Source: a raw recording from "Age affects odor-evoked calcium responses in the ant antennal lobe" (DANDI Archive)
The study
The authors image odour responses in the antennal lobe of living clonal raider ants (Ooceraea biroi), about two weeks or two months old, to ask whether odour coding differs with age. They use five general odorants, two alarm pheromones and a paraffin oil solvent control.

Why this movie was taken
It is one of many recordings in that comparison, not chosen for what it shows. A 20-day-old worker receives 48% 3-hexanone, a general odorant, triggered from 2.4 to 7.4 s. GCaMP6s in Orco-positive olfactory sensory neurons reports calcium in their axons in the glomeruli (two-photon). Right antennal lobe; up is lateral, right is anterior. Top row: mean of 4 planes 25-70 µm deep; bottom row: 85-130 µm. Left: fluorescence, contrast set separately for each row. Right: dF/F against the first 3 volumes (dark grey no change, brighter a rise, black a fall). 40 volumes, 1.21 s apart, 0 to 47.18 s; 0.385 µm per pixel. Only 8 of 33 planes are used, so other glomeruli are missed. Planes are aligned in x and y only; depth shifts can cause flicker or mottling, and bleaching is uncorrected.

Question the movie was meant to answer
Does calcium in the antennal lobe change around the 3-hexanone stimulus, and if so where, when and for how long?

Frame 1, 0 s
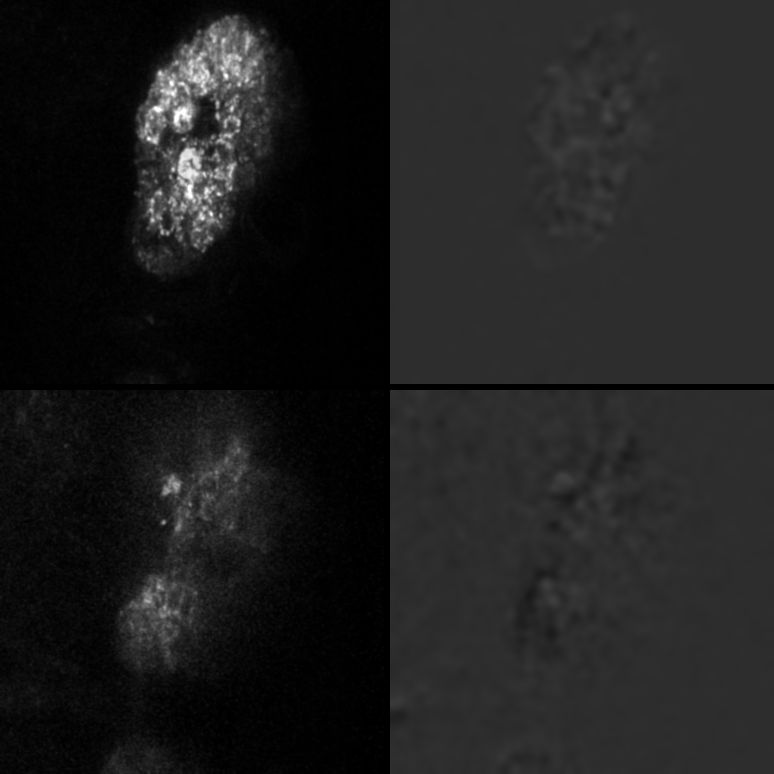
The clonal raider ant's antennal lobe is the first relay for smell. Olfactory sensory neurons in the antenna detect odorants with receptors built from a tuning subunit plus Orco, and send axons into the lobe. In ants generally, axons of neurons sharing a receptor are thought to converge on the same glomerulus, where they excite projection neurons and local interneurons. GCaMP6s sits only in the sensory neurons here, so it reports calcium entering their axons and terminals as spikes arrive, not the output of the lobe. The experiment asks which glomeruli 3-hexanone recruits, and whether their calcium falls again once the odour goes.

The neurons are now in their pre-odour state. Their terminals fill the superficial lobe with a dense, punctate mosaic, including two especially bright compact patches, probably glomeruli, beside a dark gap with little labelled axon. Deeper, sparser signal forms a lateral field and a rounder medial cluster. This brightness mixes axon density, sensor expression and resting calcium, so it does not show that those glomeruli are active. dF/F is nearly flat at both depths, partly because this volume belongs to its own baseline; the faint paired light and dark mottling deeper down fits small tissue shifts better than firing.

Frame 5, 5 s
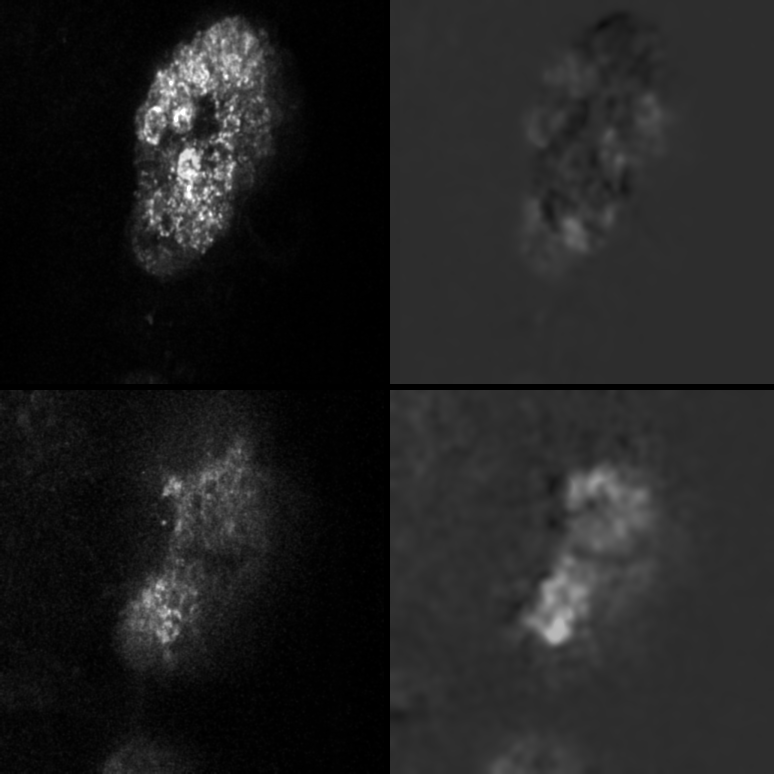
3-hexanone has probably reached the antenna and recruited a subset of sensory neurons, whose spikes now bring calcium into their terminals. The deep terminals stay near baseline, apart from mottling, through 3.6 s, then GCaMP6s rises by about a third in both deep regions by 4.8 s, about 2.4 s after the trigger. That lag probably combines odour travel, receptor activation and the sensor's slow rise; sampling every 1.2 s cannot separate them.

The response is regional: it fills much of the deep lateral field and the anterior part of the medial cluster, peaking near its medial end. The compact bright patch posterior to the lateral field does not rise, so resting brightness did not predict recruitment. Several glomeruli are probably active, though their borders blur together. A separate labelled structure farther medially, possibly the opposite antennal lobe, rises by about 30% in the same volume. Superficially, patches at the anterior margin and medial end rise more weakly among dark mottling, so a depth shift may contribute there. The deep rise is broad and mostly one-signed, which favours calcium over movement.

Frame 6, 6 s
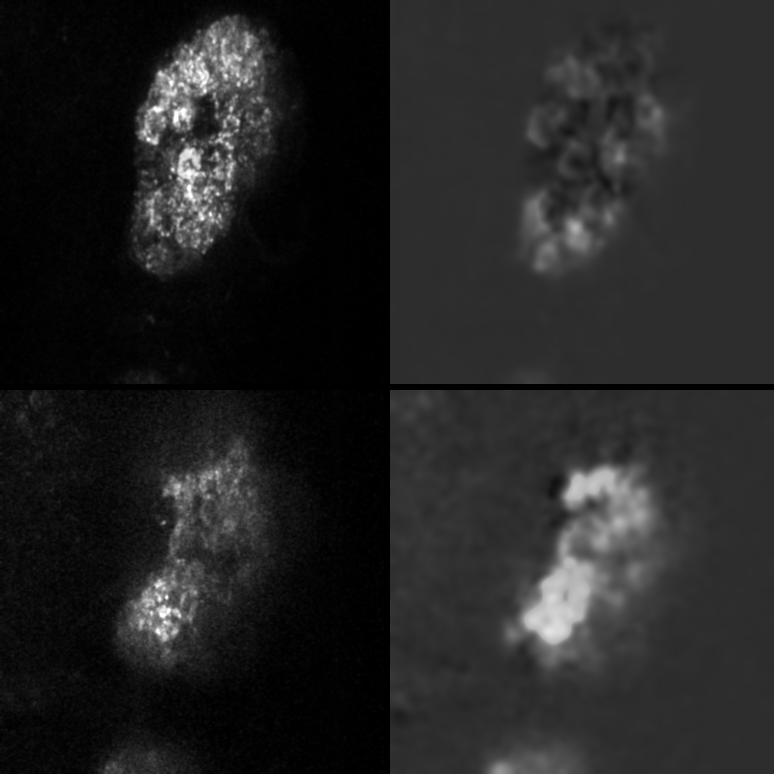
The recruited sensory neurons are still firing into the odour pulse, and calcium is building in their terminals faster than it is cleared. By 6 s GCaMP6s has climbed steeply across the deep lobe. The anterior medial cluster, which peaked only at its medial end at 4.8 s, is now strongly active almost throughout, and the posterior-lateral part of the lateral field has pulled ahead of its neighbours. The rest of that field rises less, leaving weak gaps, so inputs probably differ in odour sensitivity or onset. GCaMP6s's slow rise could also stretch the climb.

Superficial terminals now join more convincingly: several patches at the medial end rise by about a quarter, and the medial tip brightens in raw fluorescence too. A rounded patch at the anterior margin, probably a glomerulus, also rises clearly. The central darkening remains ambiguous with depth shift. The separate labelled structure farther medially keeps climbing with the lobe.

The compact posterior patch itself still does not brighten, although terminals directly anterior to it have nearly doubled. Its darkening rim could be movement or a small fall in its own calcium.

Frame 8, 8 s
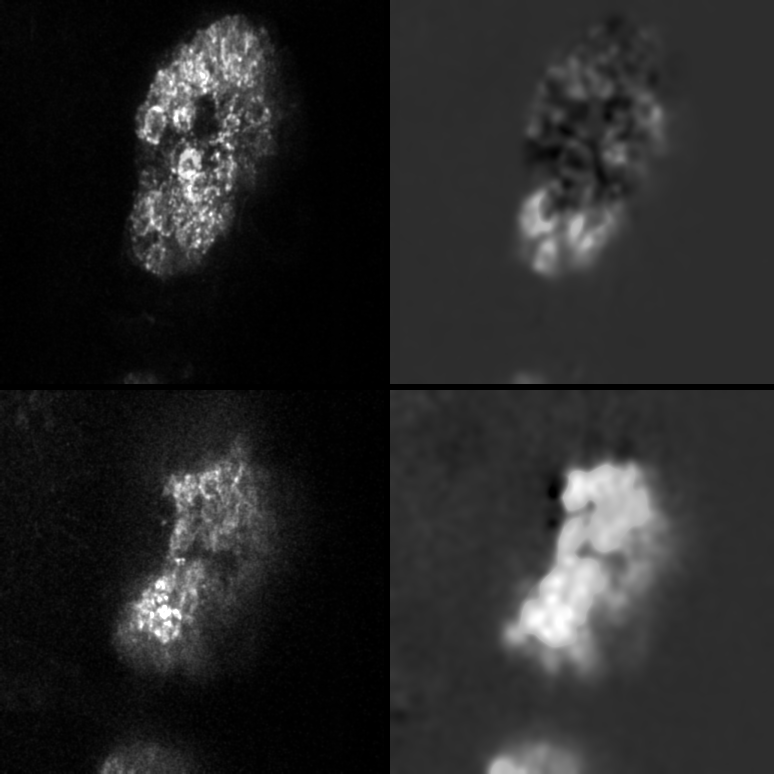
The sensory neurons are still loading their terminals with calcium about 1 s after the odour trigger ended. Odour probably lingers at the antenna, as expected if it arrived late, and GCaMP6s's slow kinetics may prolong the climb, so continued firing cannot be read directly from this volume.

The deep lateral field changes most: its weaker areas rise through 7.3 s and largely merge by 8.5 s, while the anterior medial cluster climbs further and remains strongest at its medial end. Later-rising terminals may belong to less sensitive neurons; merging may also reflect out-of-focus light from bright neighbours.

Superficial terminals at the medial end strengthen as separate patches with darker gaps, suggesting that only some glomeruli there are recruited. Central darkening deepens as the raw texture shifts, which favours depth movement, though suppressed resting activity is possible. The separate medial structure also rises steeply; if it is the opposite lobe, both antennae probably received odour.

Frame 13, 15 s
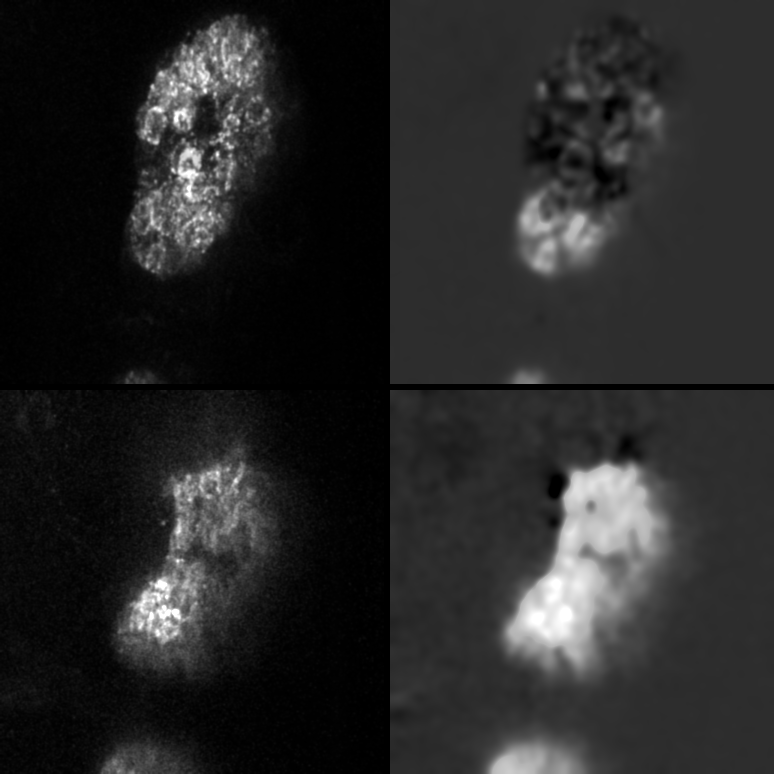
The sensory neurons' terminals now reach their calcium peak and turn into a slow, shared decline. GCaMP6s is highest at 10.9 s in both deep regions, about 3.5 s after the trigger ended: roughly 170% above baseline in the lateral field and 190% in the medial cluster, whose posterior side has filled in. By 14.5 s each has lost about one seventh of its rise. Only the posterior-lateral part of the lateral field crests a volume earlier, by too little to separate from noise. Such common timing fits a shared driver, such as odour concentration at the antenna, better than differing adaptation.

Calcium is still far above baseline about 7 s after the trigger ended. Sensor decay alone probably would not hold it so high; lingering 3-hexanone with continued firing, or slow clearance from heavily loaded terminals, is likely, but this movie cannot separate them.

Superficial medial patches also peak near 11 s and then fade by about a fifth, still separated by darker gaps. The separate medial structure peaks a volume later, at 12.1 s. The ring-like central darkening looks like tissue displacement. The dark spot beside the lateral field marks the compact patch, which has lost about a third of its fluorescence; a depth shift or a real fall in calcium could cause that.

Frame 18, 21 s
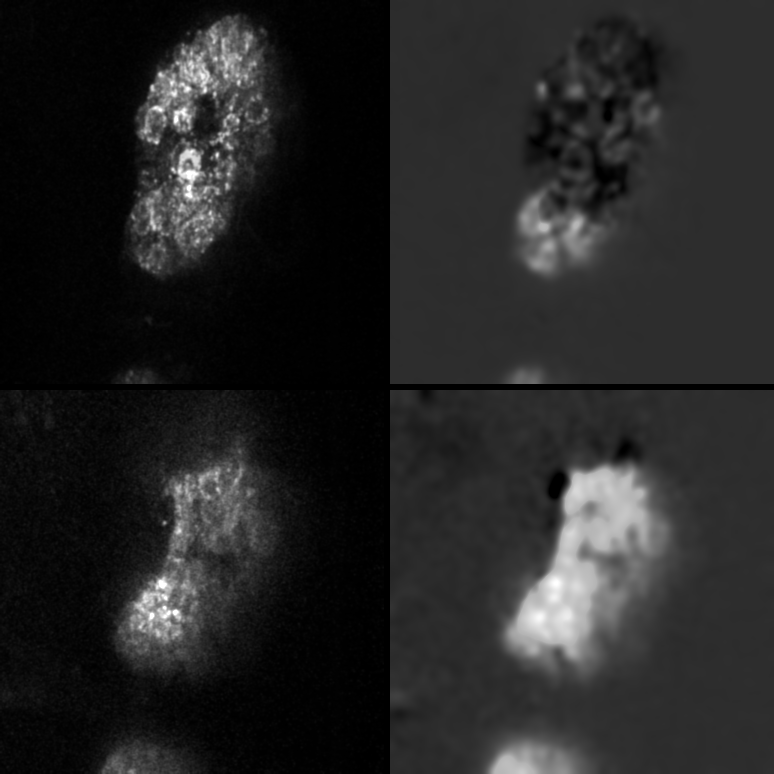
The sensory neurons' terminals are now clearing calcium slightly faster than it enters, so the whole response is subsiding slowly. In the deep medial cluster, GCaMP6s dims gradually from 14.5 to 20.6 s, in raw fluorescence as well as dF/F. Its brightest spots lose their lead but stay highest, and the lateral field fades by a similar fraction, about a quarter. No recruited deep region returns to baseline, and the response map keeps its shape, so the same inputs appear to be winding down together rather than handing over to others.

GCaMP6s in other neurons usually decays within seconds, so calcium this high some 13 s after the trigger ended probably needs residual firing or slow calcium extrusion. In fly sensory axons, the odour pattern gives way to a different one once the odour ends (PMC5960692); the preserved map here therefore leans toward lingering 3-hexanone or slow clearance over receptor after-responses. Bleaching may add to the decline.

Superficial medial patches also weaken, the anterior one more clearly, but they dip and partly recover around 17 s, so depth flicker blurs their timing. The compact patch beside the lateral field stays dark, still without a clear choice between displacement and lower calcium.

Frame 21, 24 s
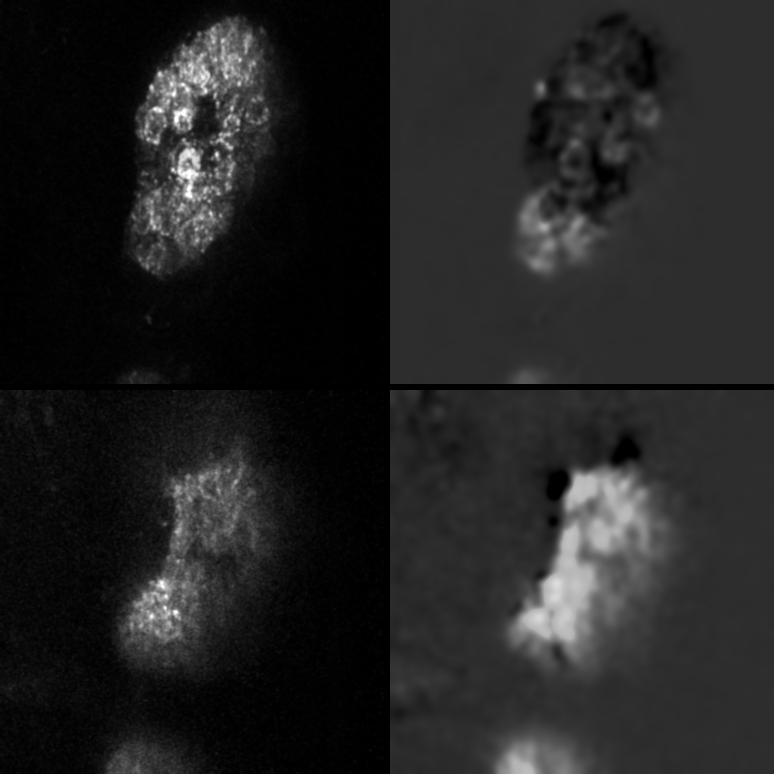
The sensory neurons' terminals keep clearing calcium, but one abrupt step in the deep lobe is too fast to be clearance alone. In the deep medial cluster, GCaMP6s still holds at 21.8 s, then loses in one volume, at 23 s, about as much as over the previous seven seconds. The posterior-lateral edge falls most, leaving a narrower active core that stays highest, and raw fluorescence dims too. The lateral field drops in the same volume, though less, with gaps reopening between patches that may be separate glomeruli.

Superficial medial terminals show no such step at 23 s, and small dark spots appear along the posterior-lateral edge while the superficial texture shifts. The deep tissue therefore probably moved in depth, exaggerating a slower loss. That edge was also among the last areas to fill, so its neurons could be less sensitive and drop out early as 3-hexanone thins, but the step is not good evidence for it.

The separate medial structure dims more gradually, mainly on its posterior side, which fits a shared odour decline. Superficial medial patches weaken but persist, so recovery remains incomplete about 17 s after the trigger ended.

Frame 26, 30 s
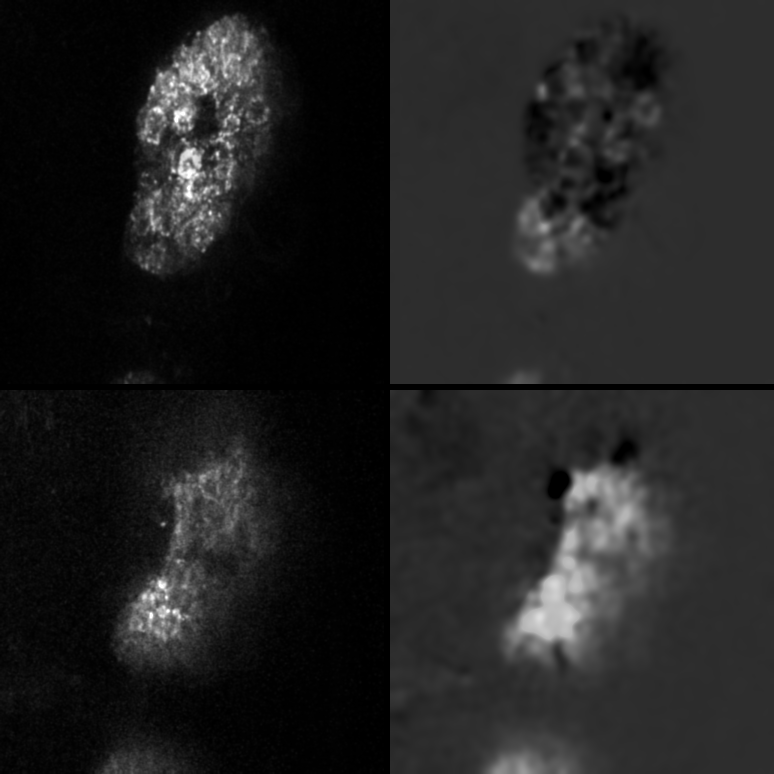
The sensory neurons' terminals keep clearing calcium, and the response is narrowing onto parts of the deep medial cluster. GCaMP6s stays high at its medial end, where bright puncta persist in raw fluorescence, and in a rounded patch on its lateral side, which hardly changes from 25 to 30 s and matches the medial end by then. The cluster's anterior flank and the lateral field each lose more than a quarter of their signal, and the strip joining them fades too; the lateral field breaks into patches, with gaps widening from about 28 s. Some terminals may extrude calcium more slowly, or their receptors may still detect traces of 3-hexanone; decay alone cannot tell these apart.

The whole deep lobe brightens slightly at 25 s and the posterior edge of the medial cluster partly refills, so its sudden loss at 23 s was probably largely tissue displacement. This weakens the idea that less sensitive inputs dropped out there first.

Superficial medial patches weaken, the anterior one nearly to baseline, while the darkening elsewhere changes pattern, as expected from movement. The separate medial structure dims too. Recovery remains incomplete about 23 s after the trigger ended.

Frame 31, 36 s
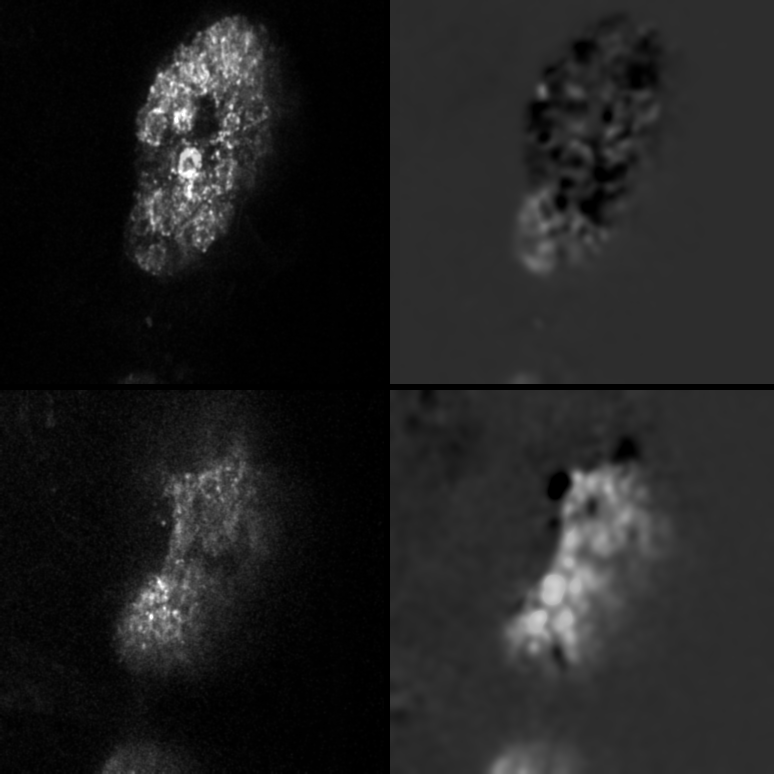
The sensory neurons' terminals keep clearing calcium, but at unequal rates within the deep medial cluster, so its merged active core separates into a few distinct patches. From about 33 s GCaMP6s falls between and within the more medial patches, and their bright puncta dim in raw fluorescence. One rounded patch on the cluster's lateral side, near the strip to the lateral field, loses only about a tenth of its rise while the medial end loses nearly a third, so it is now the strongest. The inputs highest at the peak are not the slowest to recover.

Each patch may be a glomerulus, with neurons differing in residual firing or calcium extrusion, though image smoothing could round small clusters of bright terminals, and less glare from neighbours also sharpens them.

The lateral field and the medial cluster as a whole lose calcium by similar fractions. Both dip around 35 s and rebound at 36 s; such a brief, shared swing is more like a depth shift than new firing. The separate medial structure also fades, and the anterior part of the superficial medial terminals is back near baseline. About 29 s after the trigger ended, deep terminals remain well above baseline.

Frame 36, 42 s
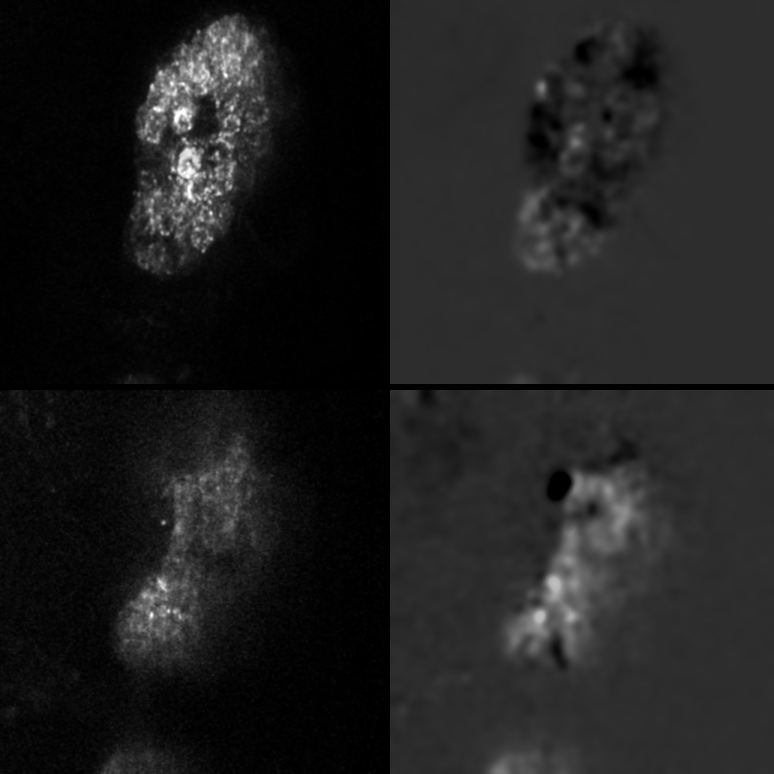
The sensory neurons' terminals keep clearing calcium, and the two deep regions now wind down in step. GCaMP6s falls through most of the medial cluster after 38 s and its puncta dim in raw fluorescence, leaving small bright cores. The cluster and the lateral field each lose a little over 40% of their remaining signal by 42 s, so the gap between them narrows only because both shrink. Equal fractional loss fits a shared decline in odour or similar extrusion, and needs no difference between the regions.

The rounded patch that had barely faded now shrinks and dims at the same rate, so slow recovery is not a secure property of that input. Its remaining core could be a few terminals rather than a whole glomerulus.

Superficial medial terminals weaken to within a few percent of baseline on average. The central darkening there lightens around 39-40 s while the raw texture changes, as if tissue is partly returning to its starting depth; this further weakens the case for inhibition in the central superficial lobe. About 35 s after the trigger ended, deep calcium still exceeds baseline, and the separate medial structure remains raised as well.

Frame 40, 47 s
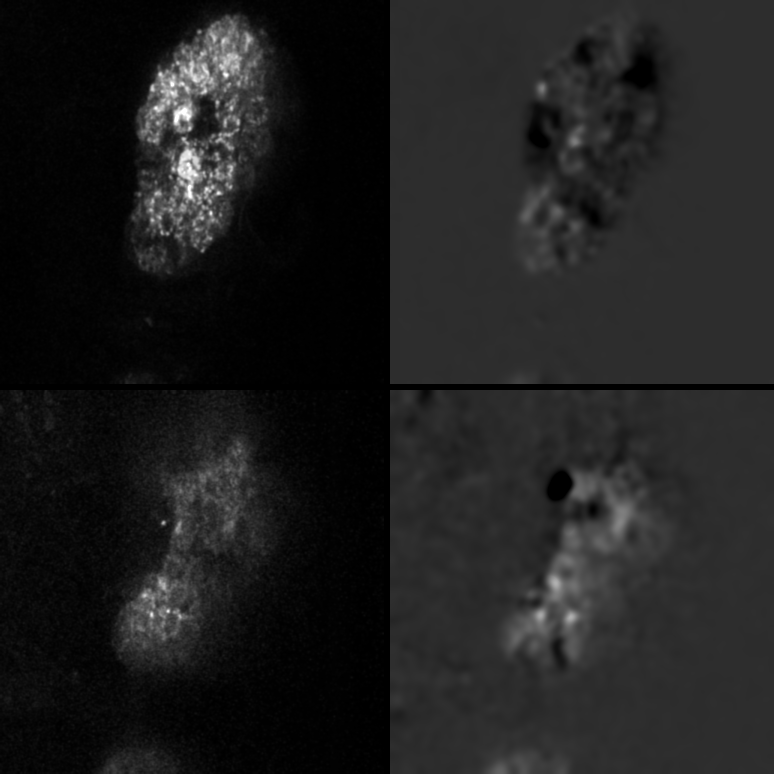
The sensory neurons' terminals are still clearing calcium, now slowly, and recovery is unfinished when the recording ends about 40 s after the trigger ended. In the deep medial cluster, GCaMP6s fades between the small cores. The rounded patch near the connecting strip dims to roughly the level of two neighbouring cores, so it no longer stands out. The lateral field also thins, mainly along its lateral side, while a patch in its anterior part persists. Dark notches along the cluster's posterior edge come and go, so they are probably movement.

Both deep regions keep only about a tenth of their peak rise, and the separate medial structure slightly more. Superficially, the posterior medial terminals and the medial tip stay slightly raised, while the anterior ones are at or just below baseline. Bleaching would lower the signal, so it cannot explain what persists; residual odour-driven firing or slow calcium extrusion could, though a lasting depth shift may sustain individual spots.

Overall, 3-hexanone recruits mainly deep inputs within about 2.4 s of the trigger, peaks in both deep regions at about 11 s, and leaves a tail outlasting the pulse. Without the solvent trial here, odour specificity remains untested.

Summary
Olfactory sensory neurons carry odour signals from the antenna to glomeruli in the antennal lobe. GCaMP6s reports calcium entering their terminals, the lobe's input rather than its output. Before odour, resting fluorescence marks the terminals but dF/F is nearly flat. Through 3.6 s the deep terminals stay near baseline; by 4.8 s, about 2.4 s after the trigger, calcium rises in the deep lateral field and anterior medial cluster. Both fill further through 8.5 s, joined by separate superficial patches at the medial end and a rounded one at the anterior margin. Both deep regions peak together at about 11 s, well after the trigger ends at 7.4 s, at roughly 170-190% above baseline. Calcium then falls slowly and by similar fractions, reaching half its peak at about 23 s, where a depth shift exaggerates the drop. From about 33 s the medial cluster resolves into small bright cores, and by 47 s both deep regions keep only about a tenth of their peak rise. Lingering odour, continued firing and slow calcium extrusion could each sustain this tail. Central superficial darkening probably reflects tissue movement, not inhibition.

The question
Partly answered. Calcium clearly rises around the stimulus: the 0 s frame is nearly flat, and by 8 s the deep lateral field and medial cluster are strongly raised, with weaker superficial patches medially and anteriorly. Onset falls between 3.6 and 4.8 s, the deep peak near 11 s, and the 21, 36 and 47 s frames show a slow, incomplete decline. The total duration is therefore unknown, but exceeds 40 s.

The movie does not identify glomeruli, because borders blur and most planes are missing. Movement makes superficial falls and some small spots unreliable. One trial without its solvent control cannot show that 3-hexanone caused the rise. Other recordings help: this ant's second 3-hexanone trial raises the same deep regions, peaking at about 13 s, while 4-methyl-3-heptanol with the same timing raises only small patches of the medial cluster. Airflow alone is therefore unlikely, but the solvent remains untested.

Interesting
1. A separate labelled structure farther medially rises by 4.8 s, together with the lobe, and fades with a similar prolonged course. It rises again in this ant's second 3-hexanone trial but not with 4-methyl-3-heptanol. If it is the opposite lobe, odour probably drove both antennae. The rise is secure, the identity is not. A wider field of view and odour confined to one antenna would test it.

2. Calcium outlasts the trigger by about 40 s, longer than GCaMP6s decay alone should allow. The tail is secure in the deep regions; its cause is unknown. The response map keeps its shape for many seconds after the trigger, whereas in fly sensory axons the odour pattern breaks down once the odour ends (PMC5960692), which leans toward lingering odour or slow extrusion. Measuring odour at the antenna with a photoionisation detector, alongside sensillum recordings, would separate them.

3. A compact bright patch beside the lateral field never joins the response: it darkens by about a third as its neighbours peak and keeps falling to the end. A similar dark spot appears there in the second 3-hexanone trial. It could be an input that 3-hexanone suppresses, or tissue shifting in depth, but neither is shown. A bright superficial patch also looks ring-like for much of the time from 4.8 to about 39 s, but briefly before odour too, so tissue moves even without it. Three-dimensional registration with a calcium-insensitive marker, plus filming the ant, would separate movement from suppression.

